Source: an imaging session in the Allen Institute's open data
# A cortical clock that slips with the eye: firing order, blank screens and running in mouse visual cortex

When a mouse watches the same short sequence of striped patterns again and again, neurons in its visual cortex fire one after another, in a chain regular enough to tell the time by. Such a chain looks like a memory of the sequence. In this mouse, much of its fine timing had a simpler source. When the animal's eye came to rest a few degrees to one side, cells in the middle of primary visual cortex fired tens to hundreds of milliseconds earlier or later, by nearly the amount that geometry predicts. Cells in the next visual area were much less affected.

Two other features stood out. One neuron in six was more active on a blank screen than during any of the moving stripe patterns. And during the repeating sequence, running quietened the top of the cortex while rousing its depths. Surprise, which the experiment was built to study, added comparatively little.

## The circuit and the experiment

Signals from the eye pass through the thalamus to primary visual cortex (V1), arriving mainly in layer 4. They spread up to layers 2 and 3, down to layer 5, and on to neighbouring areas such as the lateromedial area (LM). One theory holds that these circuits learn to predict their input and emphasise whatever violates the prediction.

A five-month-old female mouse, head-fixed but free to run on a disc, watched a screen for 74 minutes without task or reward. Her neurons, excitatory and inhibitory alike, carried a fast calcium indicator concentrated in the cell body. A two-photon microscope followed 1,990 of them about 11 times a second, at four depths in each of V1 and LM. Response sizes below are percentage changes in fluorescence.

The shallow planes, at a nominal 68 µm, probably lay in upper layer 2/3. The middle planes, near 207 µm, held small, densely packed cells and may have been close to layer 4. The deep planes, at 317–393 µm, held larger cells and may have reached layer 5. These layer assignments are guesses from appearance, and assume that the nominal depths are underestimates.

The main stimulus was a cycle of four drifting gratings (horizontal, oblique, vertical, the same oblique again) and a grey pause, each lasting 267 ms. It ran 1,248 times, in what was labelled the first session of the series. In 140 cycles the vertical grating was replaced by the horizontal one, the oblique one, grey or a uniform flash, 35 times each. Other blocks showed gratings in random order or at irregular intervals, one continuous grating, small patches and a noise movie.

Two thirds of the cells distinguished among grating directions: 37% in the shallow planes, 79% in the middle, 85% near 320 µm and 58% in the dimmer, deepest planes. A similar rise from layer 2 to layer 4 is known from other mice (O'Herron et al., 2020).

## 1. Gaze shifts the fine timing of the chain

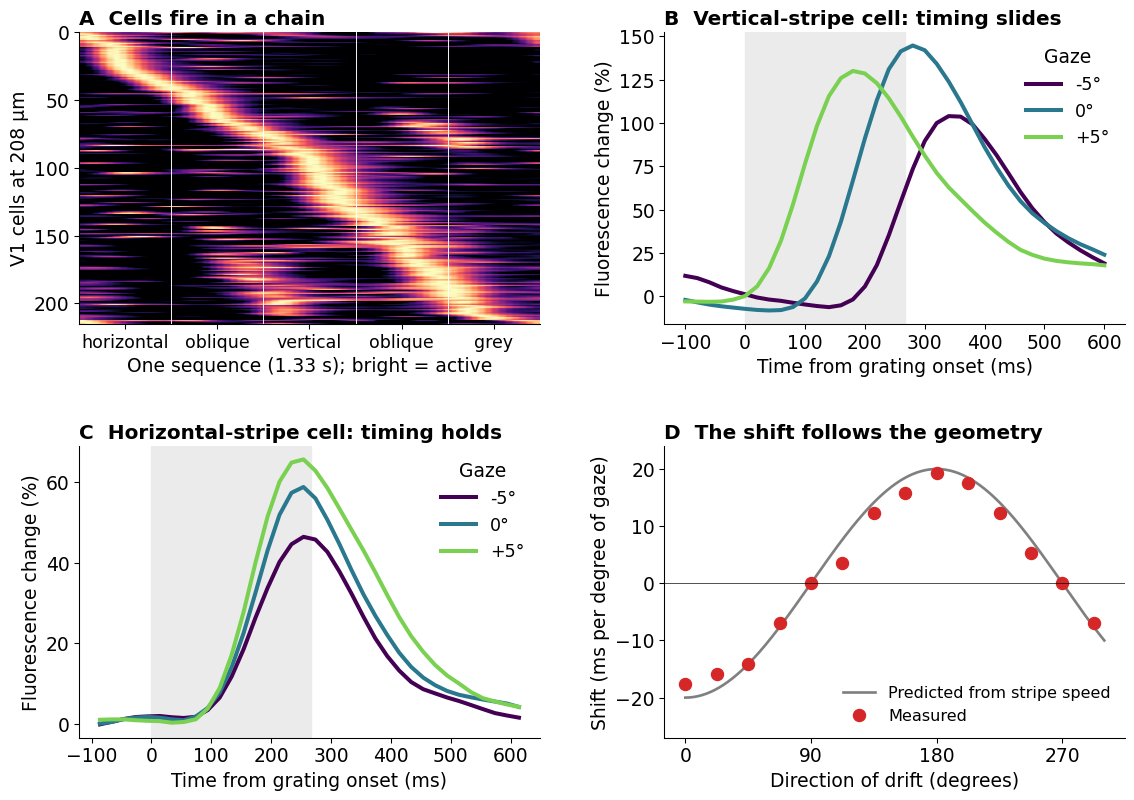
Each cell had its moment in the cycle, and together the cells covered all of it (panel A). The broad order followed from stimulus preference: a responsive cell's reactions to gratings in random order predicted its course through the cycle (median correlation 0.75). A single snapshot of the whole population gave the time within the 1.33-second cycle with a median error of 16 ms. The chain changed little with practice. With gaze and running held alike, 79% of 399 strongly responding cells peaked within 60 ms of the same moment early and late in the 28-minute block, and their responses kept 96% of their size.

The chain did change with the eye, which shifted among horizontal positions spanning about 15°. In middle-depth V1, responses to the vertical grating moved by a median of 16 ms for each degree of gaze (97 cells; panel B shows one). Responses to the oblique gratings moved by about 9 ms per degree. Responses to the horizontal grating did not move (83 cells; panel C). Over the eye's range, the vertical-grating shift amounted to about 0.2 seconds, and many cells faded as their moment slid past the start or end of that grating.

The likely mechanism is classical. A "simple" cell has separate zones that prefer light and dark, and it fires when a stripe lines up with them (Hubel and Wiesel, 1962). These stripes drifted at 50° per second and always started from the same position. Moving the eye one degree across the stripes should therefore change their arrival by 20 ms, while moving it along them should do nothing. Reversing the drift should turn an advance into a delay.

Separate blocks with 14 drift directions bore this out (panel D). The shift followed a cosine of direction, with a correlation above 0.99 and a peak of 18 ms per degree. The scale in degrees came independently, from how far the cells' receptive fields, the patches of screen they respond to, moved with the eye.

Gaze and running were correlated, but the shift persisted within running alone and within stillness alone, at 11 and 14 ms per degree. Arousal also could not readily produce a shift that reverses with drift direction. In this plane, time in the cycle predicted 12% of the cells' frame-to-frame variation in held-out cycles. Adding gaze raised that to 20%, whereas adding running and pupil size raised it to 17%. Some of what looks like neural noise is a faithful report of a displaced image.

## 2. LM better tolerates gaze shifts that rearrange V1

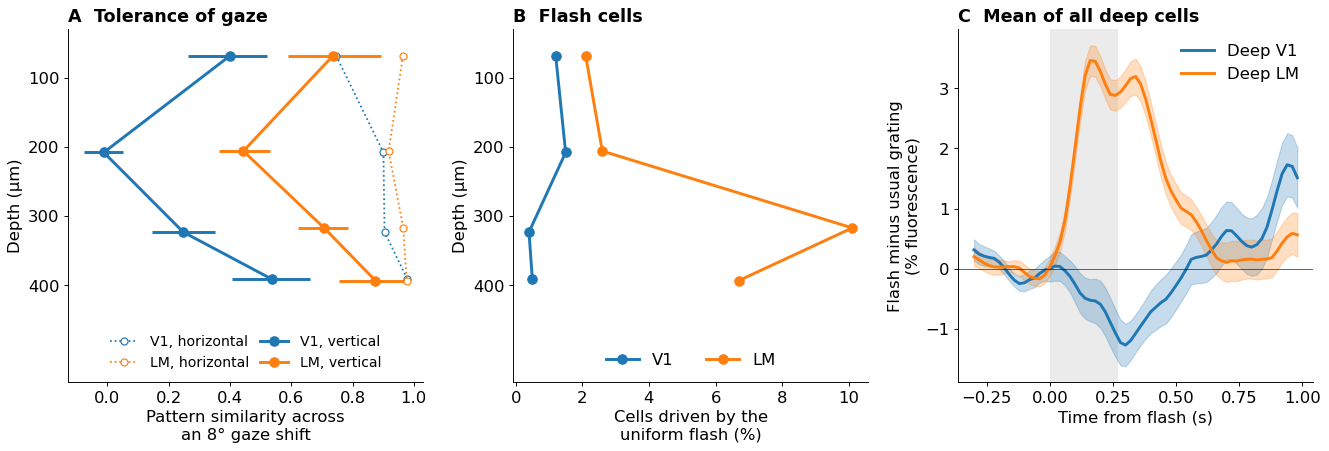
A gaze shift of about 8°, a third of the stripe spacing, almost completely rearranged the response of middle-depth V1 to the vertical grating. On a scale where 1 means the same cells responding at the same moments and 0 means no resemblance, the patterns before and after the shift scored close to 0 (panel A). Shallow V1 scored 0.40, and the two deep V1 planes scored 0.25 and 0.54.

LM was more tolerant, scoring 0.74, 0.44, 0.71 and 0.87 from top to bottom. In both areas the middle plane was the most sensitive. These values come from running periods. When the mouse was still, LM kept its advantage in the middle and deep planes, but the two shallow planes scored alike. For the horizontal grating, which a sideways glance leaves unchanged, every plane scored at least 0.75.

This fits the textbook idea that cells further along the pathway pool inputs tuned to different stripe positions, keeping orientation while discarding exact position.

Slower calcium signals can mimic some of this tolerance. Transients halved in under 0.15 seconds in middle V1 and in about 0.2 seconds in the deep planes, and artificially slowing the middle V1 signals raised their score to 0.28. The differences between depths are therefore partly uncertain. The difference between areas is firmer, because at matched depths V1 and LM signals decayed at broadly similar rates, though it rests on one patch of each area.

## 3. A uniform flash picks out deep LM

One replacement stimulus had no stripes at all. Its recorded settings, and a trace of screen light reaching the microscope, indicate that the whole screen briefly brightened.

Deep V1 nearly ignored it. Only 2 of 444 cells there responded by more than 10%, relative both to the usual grating and to grey. In deep LM, 33 of 386 did (panel B). The shallow and middle planes of both areas had 1–3% of such cells. The average of all deep LM cells rose above its usual course on 33 of the 35 flashes, during both running and stillness, while deep V1 fell slightly below its own (panel C).

Most flash cells, 48 of 56 across all planes, responded more to the flash than to their best isolated grating. Stray light contributes roughly 1% to the early part of the average traces, but it cannot explain responses more than ten times that size in selected cells. Equally rare wrong gratings did not drive deep LM's flash cells. The flash was the only replacement shown nowhere else, so novelty could contribute, but the response barely faded over 35 repeats.

Deep LM thus contains a small group of cells that seem to favour large, featureless changes in light. One guess is that they receive input from the higher-order visual thalamus, bypassing V1. They might instead pool V1 inputs with little surround suppression. The V1 and LM fields also viewed parts of the screen 30–40° apart, so position in the visual field could contribute.

## 4. One cell in six prefers a blank screen

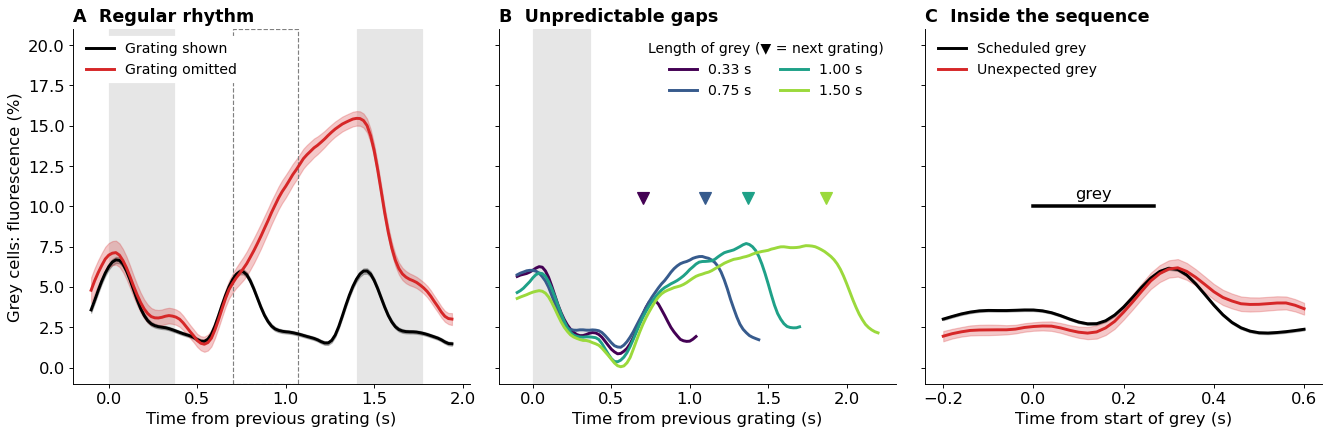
In blocks where isolated gratings arrived every 0.7 seconds, an occasional grating was left out. The cortex did not fall quiet. Mean fluorescence across all cells was 3.9% during the missing grating and 3.8% during a real one, although large calcium transients were at least a third less frequent. Different cells had taken over.

In all, 324 cells (16%) rose reliably during the gap and were more active then than during any of the 14 drifting gratings. Misaligned trial labels picked out fewer than 1% of cells. The "grey cells" made up 11–22% of every plane and were scattered among their neighbours without clustering. Of those identified in one block, more than 90% again favoured the gap over the average grating half an hour away, and about two thirds favoured it over all 14. Their signal was about seven times that of the surrounding tissue, so it was their own. They followed the noise movie as reliably as other cells did.

It is tempting to say that they detect the omission, but their timing argues otherwise. They began to climb about 160 ms after the previous grating ended, some 170 ms before the missing one was due (panel A). They kept climbing until a grating returned, then lost half their activity within about 200 ms. When gap lengths were unpredictable, 83% of them still climbed (panel B). Within the sequence, scheduled and unexpected grey brought them to about the same peak (panel C).

The simplest account is that gratings inhibit these cells and grey releases them. Electrical recordings in other mice likewise show visual cortical firing that ramps straight through an omission (Nitzan and Buzsáki, 2025). Inhibitory VIP neurons are known to be suppressed by high contrast (Millman et al., 2020), but they are too rare to supply a sixth of the population. Many grey cells are therefore probably excitatory.

Two results leave room for expectation. For the same length of grey, the climb was about 12 percentage points in the regular rhythm and only about 7 among irregular gaps. Within the sequence, the rise was slightly larger for unexpected than for scheduled grey, 3.2 against 2.3 points, though from a lower start. In both comparisons the preceding stimuli also differed, so a stronger rebound from inhibition is an equally plausible cause.

## 5. A wrong grating is treated mostly as a grating

When a horizontal grating replaced the expected vertical one, the change across cells closely matched the difference between those two gratings in a random stream (correlation 0.86). Ordinary orientation preference accounted for most of the apparent mismatch response.

There was a modest excess. With running balanced, 143 cells driven by horizontal stripes responded 17% more to the misplaced grating than to the same grating in random order (95% interval 8–26%). The excess was 28% in V1 and an unreliable 5% in LM. It was not simply calcium left over from the horizontal grating that opened the cycle, because it persisted in the cells' inferred firing.

This could be a small error signal in V1, but responses to fully expected gratings differed from random order by as much, in both directions. The vertical grating drew about a quarter more in the sequence, the opening horizontal grating about the same, and the oblique grating about 30% less. Predictable input was therefore not uniformly cancelled. Adaptation could explain the weak response to the oblique, which came twice per cycle.

The cortex did not fill in the missing item. When grey replaced the vertical grating, cells that prefer vertical stripes reached 0.9%, against their usual 13%. None of the four replacements detectably changed pupil size or running speed.

Half an hour of passive exposure may simply be too little to build a strong prediction. Even after days of training, though, another study found no significant error response to substituted gratings in superficial V1, while it did find increased activity at omissions (Knudstrup et al., 2024, preprint).

## 6. Running pulls shallow and deep cortex apart

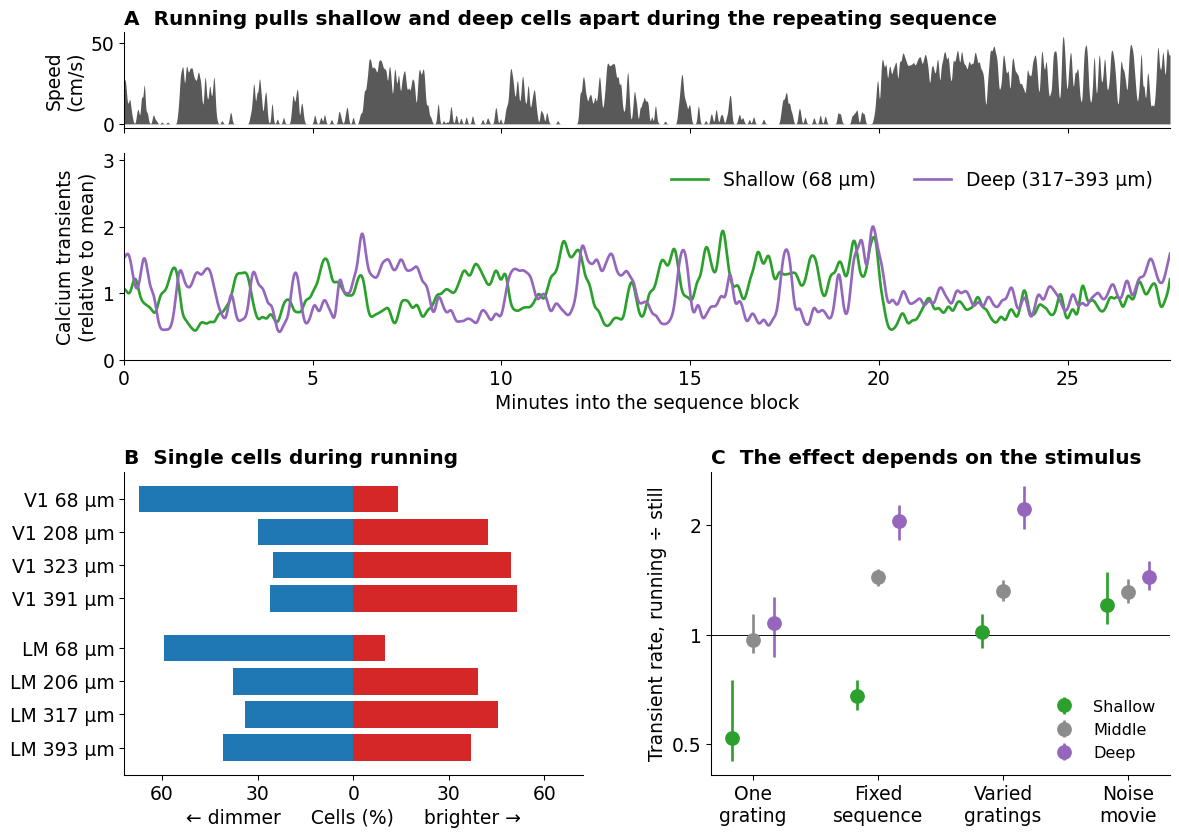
The mouse ran for 59% of the session, typically at 28 cm per second, and once for 11 minutes without a real stop. Running is well known to strengthen visual responses, and it did so here. Among 117 cells driven by the horizontal grating, 88% responded more during running at matched gaze, by a median factor of 1.9.

Overall activity told a different story. During the repeating sequence, running doubled the rate of large calcium transients in deep cells (their mean signal rose 1.6-fold) and raised it 1.4-fold in middle cells. In shallow cells it cut the rate to 0.68 of the resting value (95% interval 0.62–0.75). The two populations traded places bout after bout (panel A), although the deep increase was smaller during the long final run.

Across the session, 64% of shallow cells dimmed with running and 12% brightened. Among deep cells, 46% brightened and 31% dimmed (panel B). V1 and LM showed a similar gradient, which survived allowance for gaze. Individual cells largely kept their tendency from the first half of the session to the second (correlation 0.70).

Blood vessels can alter fluorescence during running (Yogesh et al., 2025), and the typical shallow dimming was only about 0.5%, so some of it may be optical. Counting only fast transients gives a more cautious split: 27% of shallow cells became less active and 14% more active, against 8% and 30% of deep cells.

The shallow suppression also depended on what was on the screen, which a fixed optical artefact would not explain (panel C). When one grating was repeated between grey gaps, running halved shallow transients and deep cells gained nothing, though the mouse was still for under a minute of that block. Running cut shallow transients by 20–30% during the continuous grating and the small patches, left them unchanged among varied gratings and raised them 1.2-fold during the noise movie. Even shallow cells nearly doubled their selective response to a preferred isolated grating when the mouse ran.

Running therefore seems to make the top of the cortex more selective, sparing or strengthening well-matched responses while trimming other activity. A plausible mechanism combines greater visual drive with stronger local inhibition near the surface. Acetylcholine, released during movement, may add to the deep increase, since it enhances responses in layer 5 but not layer 2/3 (Yogesh and Keller, 2024). Neither mechanism was measured here, and each kind of stimulus came at a different time in the session.

## 7. Activity on grey carries a faint trace of tuning

The session had no long rest period, but the later parts of the irregular gaps supplied about 106 seconds of blank screen. Once running, pupil, gaze and the population-wide fluctuation were set aside, cells varied almost independently.

A faint structure remained. Pairs in the same plane with similar direction preferences had a mean correlation of 0.010, against 0.002 for pairs with dissimilar preferences. The relationship exceeded every shuffled comparison and held for cells too far apart to share light directly. Grey cells formed their own loose group, correlating at 0.011 with one another and 0.002 with other tuned cells. Between V1 and LM the relationship was barely detectable.

Cells that respond together thus also fluctuate together slightly when there is nothing to see, as expected if they share inputs or preferentially connect. These gaps were brief, however, and may not represent a cortex left at rest for minutes.

## What this session suggests

In this one mouse, the response to a repeating sequence was governed mainly by present conditions: which stripes fell where on the retina, how long the screen had been blank, and whether the animal was running. Each produced something that could be mistaken for prediction, whether a clock-like chain, an omission signal or a suppressed response to a familiar stimulus. V1's extra response to a misplaced grating and the grey cells' steeper climb in a regular rhythm remain candidates for true expectation. A single session cannot say whether days of experience would strengthen them.

